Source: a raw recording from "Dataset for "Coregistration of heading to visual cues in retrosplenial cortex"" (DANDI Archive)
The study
The authors image calcium activity in mouse posterior dysgranular retrosplenial cortex, in local excitatory neurons or incoming axons, while heading changes relative to visual cues on a chamber wall. They ask how this cortex relates the sense of heading to visual landmarks.

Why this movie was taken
It is one of many recordings in which the chamber turns, the mouse moves it, or, as here, the awake head-fixed mouse is itself slowly turned by its head plate inside a still chamber. Female SKKS090, Slc17a7-Cre; TITL-GCaMP6s: excitatory neurons express GCaMP6s, brighter when calcium rises with firing. One two-photon fluorescence panel, first rotation block, lit according to the protocol. It runs 0 to 59.6 s, 150 frames about 0.4 s apart, each averaging 4 raw frames (timing taken as 10 raw frames/s; the file states about 20). Pixels 1.63 µm, field about 780 µm. Heading stays at 0° through 4.5 s, reads 343° at 6 s, then falls about 12° per second; one full turn ends at 34.9 s. Frames are digitally turned back and shifted, so edges and shading rotate and focus can vary with angle. Smoothed, fixed contrast, no bleaching correction. Cue positions not recorded. Nobody chose this clip for what it shows.

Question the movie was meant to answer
Does the activity of retrosplenial neurons vary with the mouse's heading as it is turned, and if so, in which cells?

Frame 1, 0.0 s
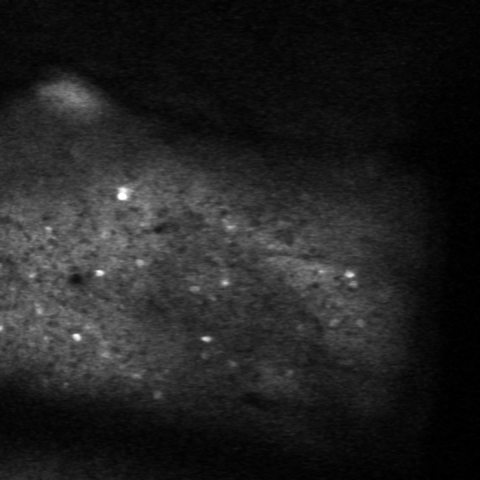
Excitatory neurons of the posterior dysgranular retrosplenial cortex sit here among their own dendrites and axons, in an awake mouse that is not yet turning (heading 0°). This cortex receives head-direction signals, notably from the anterior thalamus, and input from visual areas; other work suggests it helps anchor the sense of heading to landmarks. Spikes open voltage-gated calcium channels, calcium binds GCaMP6s, and the cell brightens within a few hundred milliseconds, then fades over a second or more, so brief bursts will appear smeared along the turn. Passive rotation will change vestibular input and the visual scene together, without the mouse steering.

At rest, firing looks sparse. About half a dozen soma-sized bodies, most about 10 to 12 µm across at half height, stand out strongly, including a tight bright pair, and more glow faintly. The grainy haze between them is neuropil, pooled signal from fine processes. Many small dark gaps within it are probably quiet cell bodies with little calcium, or unlabelled cells, while the larger round void is probably a vessel in cross-section, and the broad dim bands may be shadows of surface vessels. One frame cannot separate firing cells from those that are constantly bright through high indicator expression or poor health; only changes over time can.

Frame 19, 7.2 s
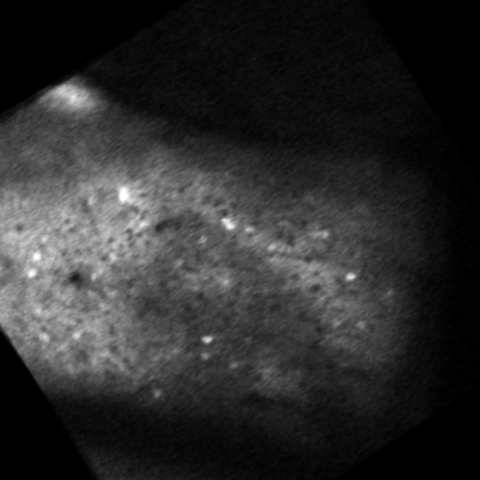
The visible set of excitatory neurons starts to change as the turn begins, with heading now about 328°, and the imaging plane starts to move at the same moment. The neuron beside the round vessel-like void and the one below it stay bright while the mouse is still, begin to dim in the first turned frame (4.8 s), and are nearly lost in the neuropil by 7.2 s. That pace would suit calcium clearing and GCaMP6s decay. But these two cells, about 110 µm apart, dim in step with each other, and the fine neuropil texture around them also changes from 4.8 s, so leaving the focal plane explains the fade at least as well as a drop in firing. A neuron above the central dim region brightens by 4.8 s and stays bright; two near the void's other side are bright at 7.2 s, one newly so. Another cell peaked at 3.6 s, before any turning, so some firing is unrelated to rotation.

The tight pair and two other cells stay bright. Neuropil brightens broadly, perhaps from sensory or arousal input, but illumination may contribute. Heading tuning needs a repeat at the same angle.

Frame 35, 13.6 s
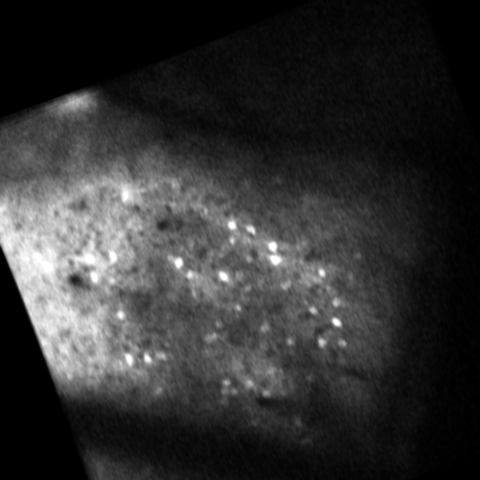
Far more excitatory neurons stand out by 13.6 s, after the heading has fallen to about 250°, but turn-related firing and a change of imaging plane are hard to separate here. A neuron touching the void appears by 8.4 s, along with a neighbour, and both stay bright for over five seconds. Between 10.4 and 11.6 s a pair near the dark band below the void and another cell above it appear almost together and persist. Cells along the diagonal row brighten more gradually, two of them strongly by 13.6 s, while a cell below the central dim region fades after 9.2 s.

Calcium rising with firing could explain each change. But quiet-cell gaps along the diagonal also vanish as others emerge, which firing would not do, so the plane probably keeps shifting. None of these cells can yet be called heading-tuned.

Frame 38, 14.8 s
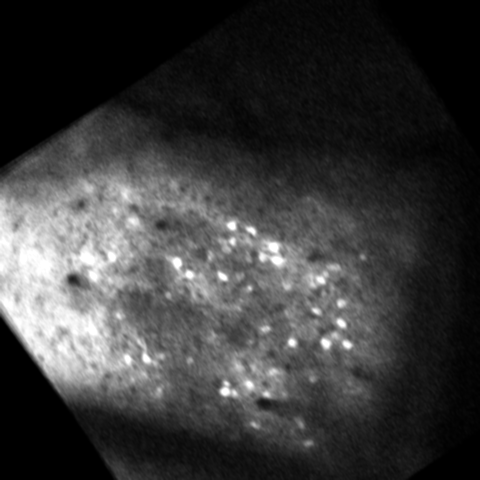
A second group of excitatory neurons is brightening as heading falls to about 237°, this time on the side of the field away from the void, while several cells on the void side weaken. Below the diagonal row, a cluster including two neighbouring cells and a third nearby strengthens stepwise over about 0.8 s, as does a small group nearer the dark band. Another cell emerges beside the tight pair, which stays bright. That pace suits calcium building up during a burst in GCaMP6s-expressing neurons.

Part of the gain is shared by everything, however. At 14.0 s the tissue brightens by roughly 10 to 25% in a single 0.4 s step, and even the dark band doubles, which calcium in these neurons cannot do. The losses are also awkward for firing. The isolated cell below the void gives up about 30% in that same step although its surroundings brighten, and a thin process, probably a dendrite, comes into view above one of the pair near the dark band. So the plane, and perhaps the light reaching the tissue, probably shifts as the mouse turns, with real firing possible on top. The next pass through this heading can test repeatability, but a shift in depth could repeat too.

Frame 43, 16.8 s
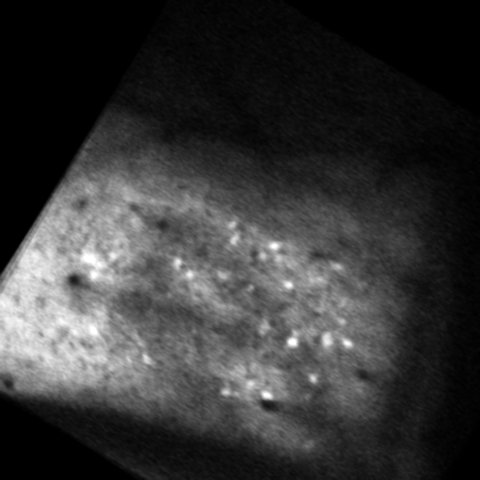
Most of the bright excitatory neurons drop out together as heading falls to about 213°, and a shift in imaging depth explains this better than a joint stop in firing. The fall starts at 15.2 s and is steepest over the next 0.8 s, when a typical bright cell loses about a third of its signal, and roughly half is gone after 2 s. That pace is not too fast for GCaMP6s, so speed alone would not rule out calcium clearance. The company it keeps does: the diagonal row, the cluster below it and the pair near the dark band all weaken together, while a thin process, probably a dendrite, appears beside the void-side cells and cell bodies emerge below the diagonal row and against the slit-like dark gap, perhaps a vessel. Losses now span both sides, so my simple tilt reading is insufficient; the whole plane probably moves too.

After 16.0 s the picture is steadier. Three cells in the lower cluster stay visible throughout, one changing outline. Real firing changes may lie beneath this, but the dropout is not evidence of heading tuning.

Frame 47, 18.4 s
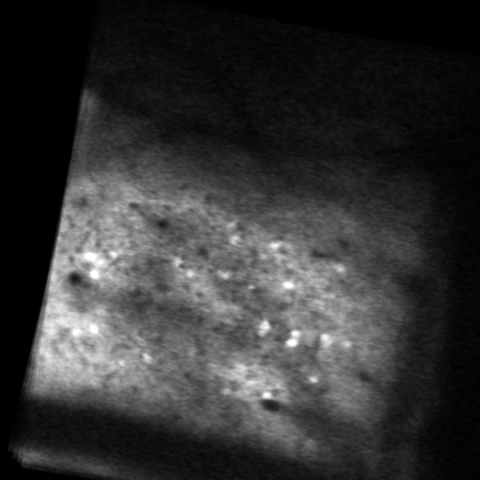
The active set changes cell by cell as heading falls to roughly 192°, rather than dropping out together as before, and this is the steadiest stretch of tissue so far. Within the lower cluster, one excitatory neuron brightens gradually over the whole 1.6 s and another emerges against its bright neighbour, while the two cells on the far side weaken, mostly in the last 0.4 s. On the void side, the neuron touching the void and the one above it simply remain visible, as they have since before 13.6 s, both close to the brightest level this display can show. A cell beside the isolated one below the void appears at about 17.6 s.

The gradual gain in the lower cluster fits calcium building up in a GCaMP6s-expressing cell, and the fine neuropil texture around it barely changes, so it is a better candidate for firing than the earlier dropout. Still, the dendrite-like process fades and small dark gaps sharpen by 18.4 s, including one beside a diagonal-row cell, so a slight depth shift probably continues and explains the abrupt losses better than calcium clearance. Heading tuning remains untested until this angle recurs.

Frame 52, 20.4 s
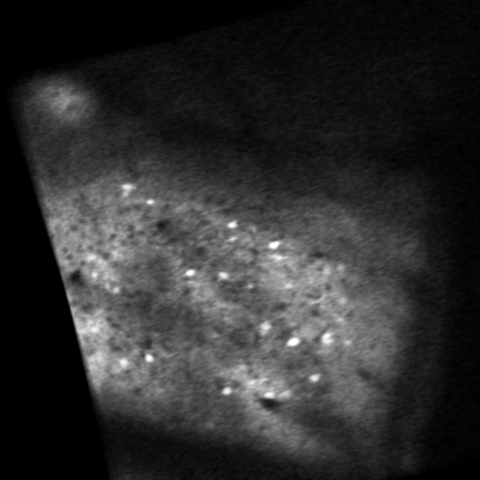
The set of visible excitatory neurons turns over again as heading falls to about 167°, probably mostly because the imaging plane moves, with some real firing possible underneath. The void-side cells hold until about 20.0 s (172°) and are falling by 20.4 s, along with a cell below the void. Over the same period a neuron along the upper tissue margin strengthens, two more emerge nearby, and another appears beside the slit-like gap. One of two touching cells in the lower cluster disappears, thin processes sharpen and the slit changes outline. Calcium changes would not reshape a vessel-like gap, so the void-side fade is poor evidence of a drop in firing.

The better firing candidates are the pair near the dark band, which brighten over more than a second, and two diagonal-row cells that follow. If these are the cells seen around 13.6 s, they light up at two widely separated headings, arguing against a single narrow preferred direction, unless depth hid them between.

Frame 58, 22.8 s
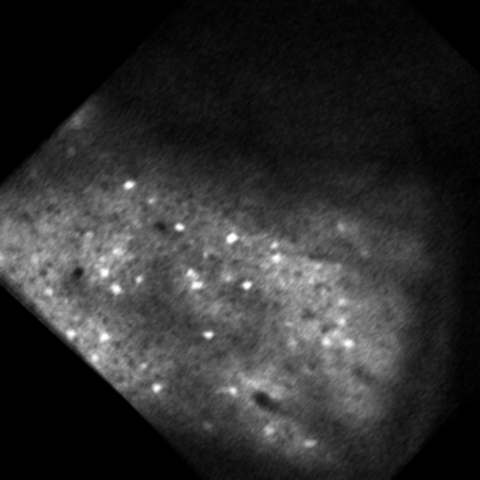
The visible set of excitatory neurons is replaced again as heading falls to about 137°, and the plane probably moves through tissue while some cells also fire. The pair near the dark band, which I had favoured as firing, starts to fall in the next 0.4 s; one of them then loses most of its signal between 20.8 and 21.2 s. That drop is fast for GCaMP6s decay and argues that depth shaped their signal. In the diagonal row, three bright cells give way to close neighbours, each displaced in the same direction by about 20 µm. Both members often show at once, so this is not one cell sliding. The slit-like gap opens as the cell against it disappears, and two cells appear beyond it.

On the void side, one neuron brightens by 21.2 s and fades after 22.0 s as another emerges closer to the void. The better firing candidates are a neuron beside a small dark gap above the central dim region and an isolated one below that region, which each brighten over about a second, though the fine neuropil texture is changing quickly as they begin. Heading preference still needs a second turn.

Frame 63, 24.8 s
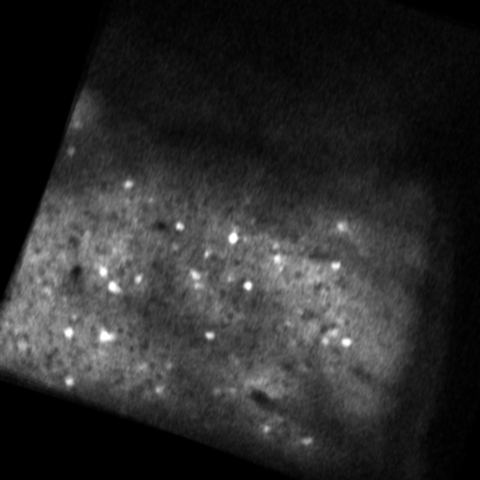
The excitatory population holds steadier as heading falls to about 111°, suggesting slower movement through depth, although smaller exchanges continue. The neuron beside the small dark gap and the isolated one below the central dim region, my earlier firing candidates, stay bright across roughly 26° of turning. The slit-like gap also largely keeps its outline. Sustained firing could do this, but so could high resting fluorescence, so persistence alone gives no preferred heading.

Against this background, a neuron along the upper tissue margin emerges between 24.0 and 24.4 s and stays, while a nearby one brightens more gradually from 23.2 s. Both are possible firing onsets. Two touching central cells instead dim together at 24.0 s, and then the formerly weaker one dominates. Another bright body becomes triangular, probably as a neighbour or process enters the plane. With a vessel-like gap beside a pale process also changing outline, residual depth shift remains likely, and heading tuning remains unproven.

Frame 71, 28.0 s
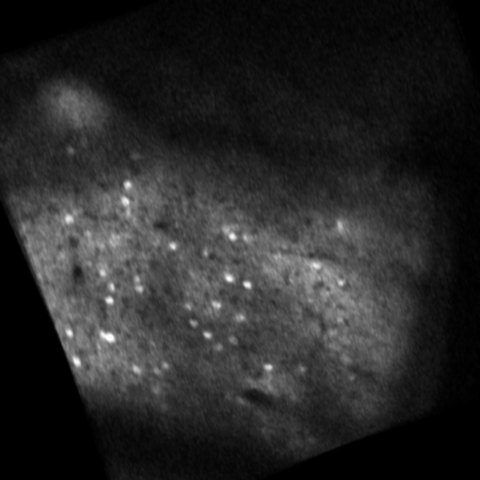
The active set of excitatory neurons is gradually replaced as heading falls to roughly 70°, with firing and slow movement through depth both likely to contribute. The neuron beside the small dark gap, my earlier firing candidate, fades between 25.2 and 26.4 s, and a neighbour about 35 µm away then brightens and stays. That fade is slow enough for GCaMP6s decay. But similar exchanges occur elsewhere: a new cell appears below two bright neighbours at 26.4 s while both weaken, and the touching central cells disappear as a neuron nearby emerges. So many staggered replacements among close neighbours suggest new cell layers entering the plane.

A neuron near the field's edge is a better firing candidate, rising from faint at 26.0 s to bright by 26.8 s. Its bright neighbour is cut off by the turning field edge, so that loss says nothing about firing. The triangular body now looks like two abutting cells, supporting my earlier neighbour reading. Heading tuning still awaits a return to these angles.

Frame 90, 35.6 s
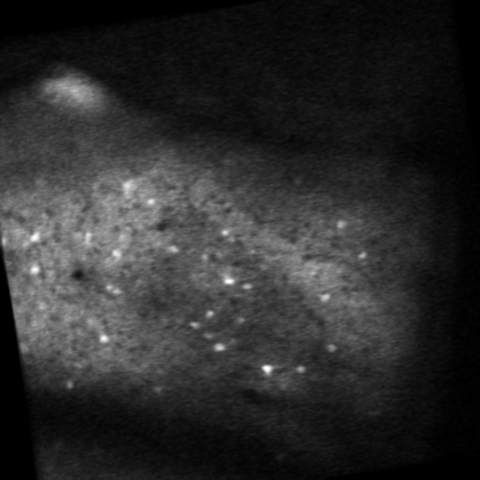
The excitatory neurons around the round vessel-like void take turns lighting up as heading falls from about 70° through 0° to roughly 350°, completing the first turn. Two cells on one side of the void are strong until 31.2 s (about 36°), then fade over the next two seconds. The neuropil texture around them changes little until about 33 s, and the pace suits calcium clearing from GCaMP6s, so their fading is among the best evidence so far for firing that falls. A neuron above the void appears between 30.0 and 30.8 s, stays bright to 33.2 s, then fades.

Depth complicates the onsets. One of the first two jumps up between 28.8 and 29.2 s, and the upper neuron arrives at 30.4 s, both while the nearby texture shifts. The void rounds up from a slit, a second vessel-like gap nearly closes, and the fading upper neuron becomes a narrow streak, perhaps its dendrite. Late in the interval several somata near the void appear within about 1.2 s, while one of the abutting pair is lost. A few cells persist across the interval, including a bright one near the closing gap, which argues against narrow tuning for them. Starting headings are now recurring, so a real repeatability test begins, though depth may recur too.

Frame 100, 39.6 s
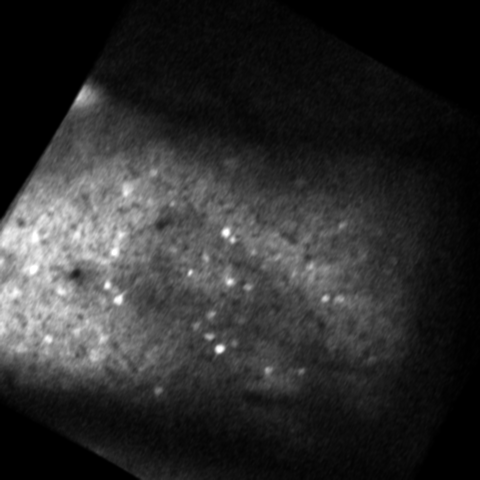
The cells near the void mostly do not repeat their first-turn pattern, as heading falls from about 350° to 303° on the second turn. A neuron below the void is bright until 36.8 s (about 335°), weakens by 37.6 s and is nearly lost by 38.4 s. It is lost at headings like those of the cell that faded at turn onset, but it lies about 40 µm from that cell's place relative to the void, so it is a different neuron. A second one near the void emerges against its neighbour between 37.6 and 38.4 s (about 317°) and stays bright, but it too sits some 55 µm from where cells came back near 312° last time. Only one small neuron just beyond the void matches a first-turn position, and it has been visible at many headings since 30.4 s.

Different neurons at matching headings fit a plane that has not returned to its first-turn depth. A cell above the void vanishes between 36.8 and 37.6 s, another appears about 15 µm away, and the second vessel-like gap changes outline. Neuropil on the void side brightens broadly, as it did last turn, which shading that rotates with the field could explain.

Farther from the void, an upper central neuron is much stronger by 38.4 s and persists, a reasonable firing candidate.

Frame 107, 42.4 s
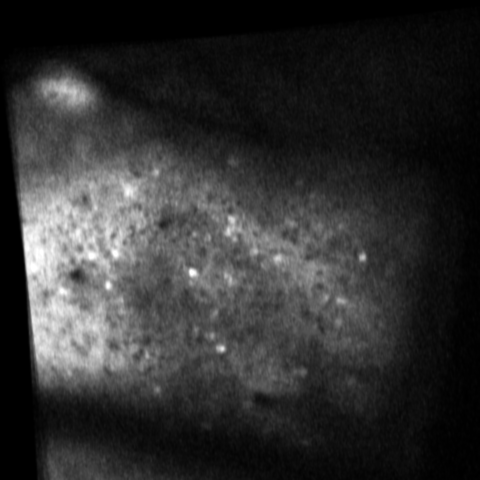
The excitatory neurons near the void again fail to repeat their first-turn pattern as heading falls from about 303° to 267°. One neuron beside the void stays bright, but about 30 µm from the cells that were bright there at these headings last turn, and its lower neighbour fades from 40.0 to 42.4 s. Cells near the dark band also fade, whereas last turn a pair there appeared between about 287° and 272°. Either the neurons are not tuned to these headings or different neurons are now in the plane.

The plane has probably moved again. Small dark gaps, probably quiet somata, sharpen around the void by 42.0 s. The upper central neuron, my recent firing candidate, gives way to two weaker bodies about 20 µm apart, so depth may have shaped its signal.

A neuron beyond the central dim region grows from a small spot to a full soma by 40.8 s and stays bright; firing or its body entering focus could explain this. Another emerges by 41.6 s far from the void.

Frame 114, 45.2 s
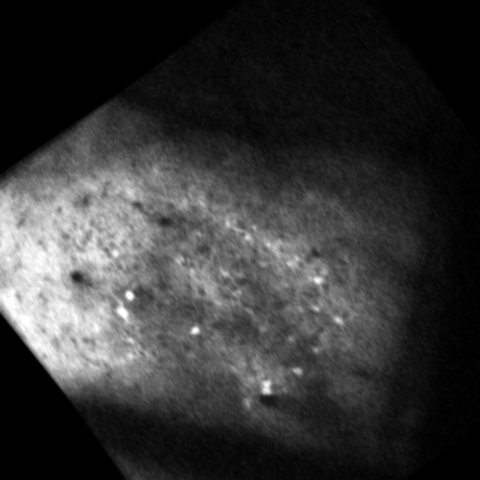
Excitatory neurons keep exchanging places in the visible set as heading falls from about 267° to 236°, with calcium changes and movement through depth probably mixed. Below the void, the neuron nearest it fades from 43.2 s and is nearly lost by 44.8 s, while two neurons about 35-45 µm away appear. One is bright by 44.0 s, the other rises sharply by 44.4 s, and both persist. A firing burst could do this, but a dark patch sharpens beside them and a thin dark, vessel-like line appears farther off, so the plane has probably shifted.

The neuron beyond the central dim region, bright since 40.8 s, fades over more than a second after 43.2 s, slowly enough for calcium clearance and GCaMP6s decay. Two neurons above the void also weaken late.

On the far side, one neuron brightens at about 256° and lasts, and another appears against the slit-like gap by 44.4 s. Void-side loss with far-side gain loosely repeats the first turn at these headings, but so could repeated tilt, and the new pair breaks the pattern.

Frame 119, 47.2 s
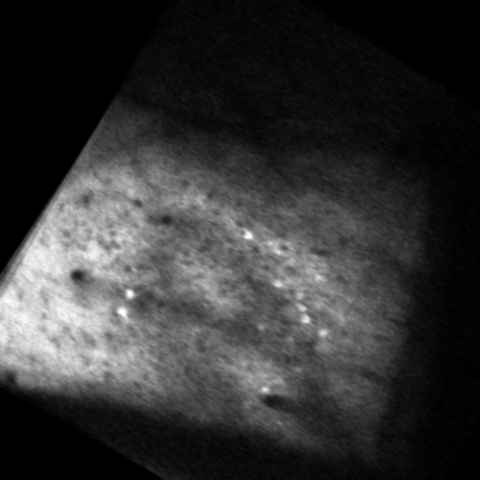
Some excitatory neurons drop out again as heading falls from about 236° to 213°, near the angle of the first-turn dropout, and depth repeating with angle explains this at least as well as tuned firing. An isolated neuron beyond the pair below the void fades gradually, losing about half its signal between 45.2 and 46.2 s (from about 236° to 225°) and most of it by 47.2 s. That pace suits calcium clearing from GCaMP6s, so reduced firing is possible for this cell. A small cell above the void and one near the slit-like gap also go. Small dark gaps, probably quiet somata, stand out more around the void while the slit widens, so the plane is probably still moving.

The loss is only partial this time. The pair below the void stays bright, through sustained firing or high baseline fluorescence. Far from the void, one neuron hands over to another about 35 µm away by 45.6 s, as new layers would. A diagonal-row neuron instead strengthens over about a second and lasts, and another nearby brightens from 46.8 s; both are better firing candidates, though not shown to be heading-tuned.

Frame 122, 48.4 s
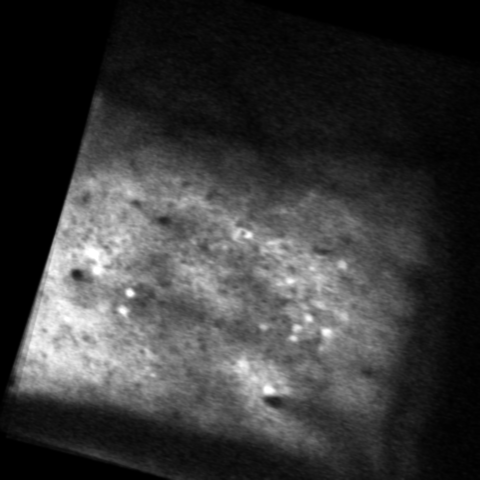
Two excitatory neurons beside the void brighten stepwise as heading falls from about 213° to 199°, the clearest firing candidates of the second turn so far. The upper one emerges by 47.6 s, the one touching the void follows by 48.0 s, and both strengthen through 48.4 s. Until 48.0 s the void, the bright pair below it and the fine neuropil texture nearby stay almost unchanged, so calcium building up during firing fits better than a local depth shift. The last step is less clean: at 48.4 s the central and far tissue brightens by about 10 to 17% at once, even the dark band doubles, and the void-side texture begins to change. Nor does the onset repeat. On the first turn, neurons at these places were already near the brightest level the display shows from about 258°, so heading alone did not set when they appeared.

The far side is less steady. Two lower-cluster cells give way to a differently placed trio between 48.0 and 48.4 s, and a diagonal-row body now partly encircles a dark gap, so the plane probably shifts there. The neuron against the slit strengthens as the slit narrows, leaving its firing uncertain.

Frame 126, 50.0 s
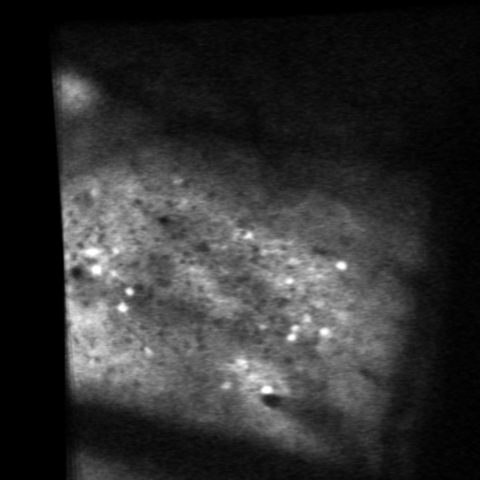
The excitatory neurons beside the void stay active or simply in focus as heading falls from about 199° to 178°, as on the first turn, when void-side cells held until about 172°. The one touching the void strengthens early and then holds near the brightest level the display shows, while the pair below remains bright, so the plane seems steadier here. The next few degrees are a useful test, because those cells then faded.

The best new firing candidate lies at the far end of the diagonal row: a faint neuron brightens over about 1.2 s and stays bright, as GCaMP6s should when firing continues, while the dark gap near it changes little.

Depth still shifts elsewhere. A small body below the bright pair appears within 0.4 s and weakens slightly, the lower trio loses one member by 49.2 s as another strengthens, and the partly ringed dark gap in the diagonal row closes beside a compact soma. Neuropil on the void side dims broadly, probably from rotating illumination rather than reduced input.

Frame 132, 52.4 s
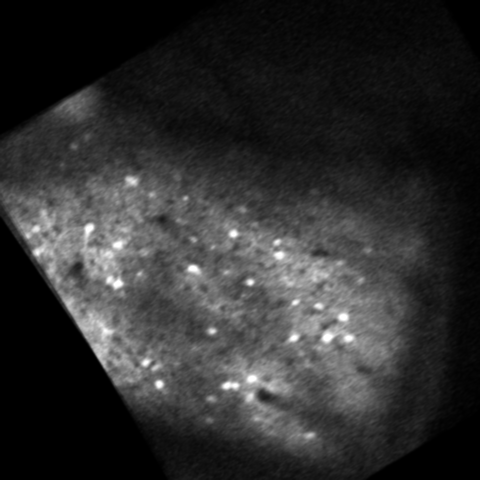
The visible set of excitatory neurons is largely replaced as heading falls from about 178° to 150°, and a new depth of tissue entering the plane explains most of it. The sharpest exchange begins between 50.8 and 51.2 s, when the central and far tissue also brightens by about 13 to 17% in one step and the neuropil texture changes quickly. The two void-side neurons hold until 50.8 s (169°) and are nearly lost by 52.0 s, close to where void-side cells faded last turn. The pair below goes one after the other, and small dark gaps blur. A soma then emerges nearby and is joined by a neighbour, while another soma appears with its process, probably a dendrite, by 52.4 s. Processes also sharpened near here last turn, so depth probably recurs with heading, weakening the void-side cells as evidence of tuning.

The neuron at the far end of the diagonal row sinks into brighter surroundings over about 0.8 s from 50.8 s. A cell that stops firing could fade at that pace, but the exchange around it weakens my firing reading there. A central neuron that brightens from 51.2 s and persists could be firing or newly in focus.

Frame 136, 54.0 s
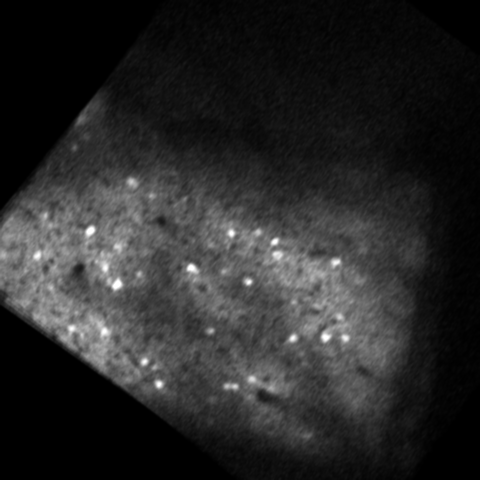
The excitatory population is partly reshuffled as heading falls from about 150° to 129°, with depth movement again the main explanation and any firing changes hidden beneath it. The soma that arrived with a dendrite-like process stays bright while the process fades over about 1.2 s, as expected if the plane now cuts the cell body but leaves its process. A nearby neuron dips at 53.2 s, partly recovers and then weakens, more like focus wobbling than firing. One at the far tissue margin peaks at 53.2 s and loses about two thirds of its signal by 53.6 s, which is fast for GCaMP6s decay; the tissue around it dims sharply in the same step, so that loss is probably not its own calcium. One lower-cluster cell dims and returns within 1.2 s, which also suggests a brief focus shift.

A neuron nearer the turning field edge strengthens by 53.2 s and holds, and one beyond the diagonal row rises from 53.2 to 53.6 s and stays. Both could be firing, but the dark gap beside the second softens. Several central neurons persist across this 21° of turning, through sustained calcium or high baseline fluorescence, which gives no preferred heading.

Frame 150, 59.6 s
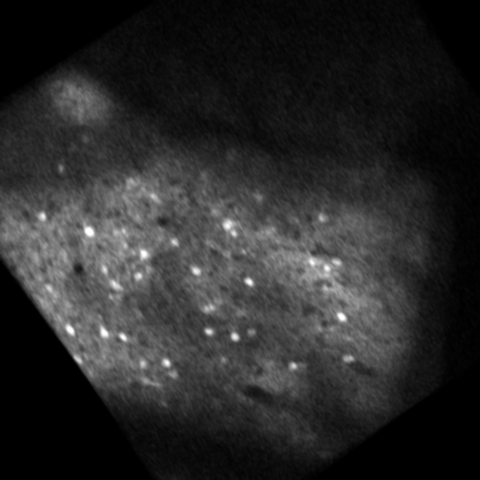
Near the void, calcium changes and movement through depth are mixed as heading falls from about 129° to 57°. The most transient signal comes from an excitatory neuron between the void and the central dim region. It stays faint at one spot until 56.4 s, is bright from 56.8 to 57.6 s (about 93° to 82°), then fades over the next 2 s, a course that suits GCaMP6s. But the neuropil texture around it changes sharply just as it brightens, several neighbours switch at the same moment, and on the first turn a cell at this place was visible at 22 to 26 s and again at 29 to 33 s. Depth may therefore have made this rise, and a single preferred heading near 88° is unlikely.

Depth explains other changes better. The bright neuron above the void is gone by 56.0 s while a second dark gap shows there, then returns at 58.0 to 58.8 s as that gap fades. Two touching central cells dim, then the weaker dominates, an exchange also seen last turn but about 20° earlier; the fine texture of the tissue also returns roughly 30° late here, so the plane seems to lag the heading on this turn.

One lower-cluster neuron brightens by 54.8 s and persists, as does a pair below the void. Across two turns, neuronal signals clearly vary with angle, but no cell is shown to be heading-tuned.

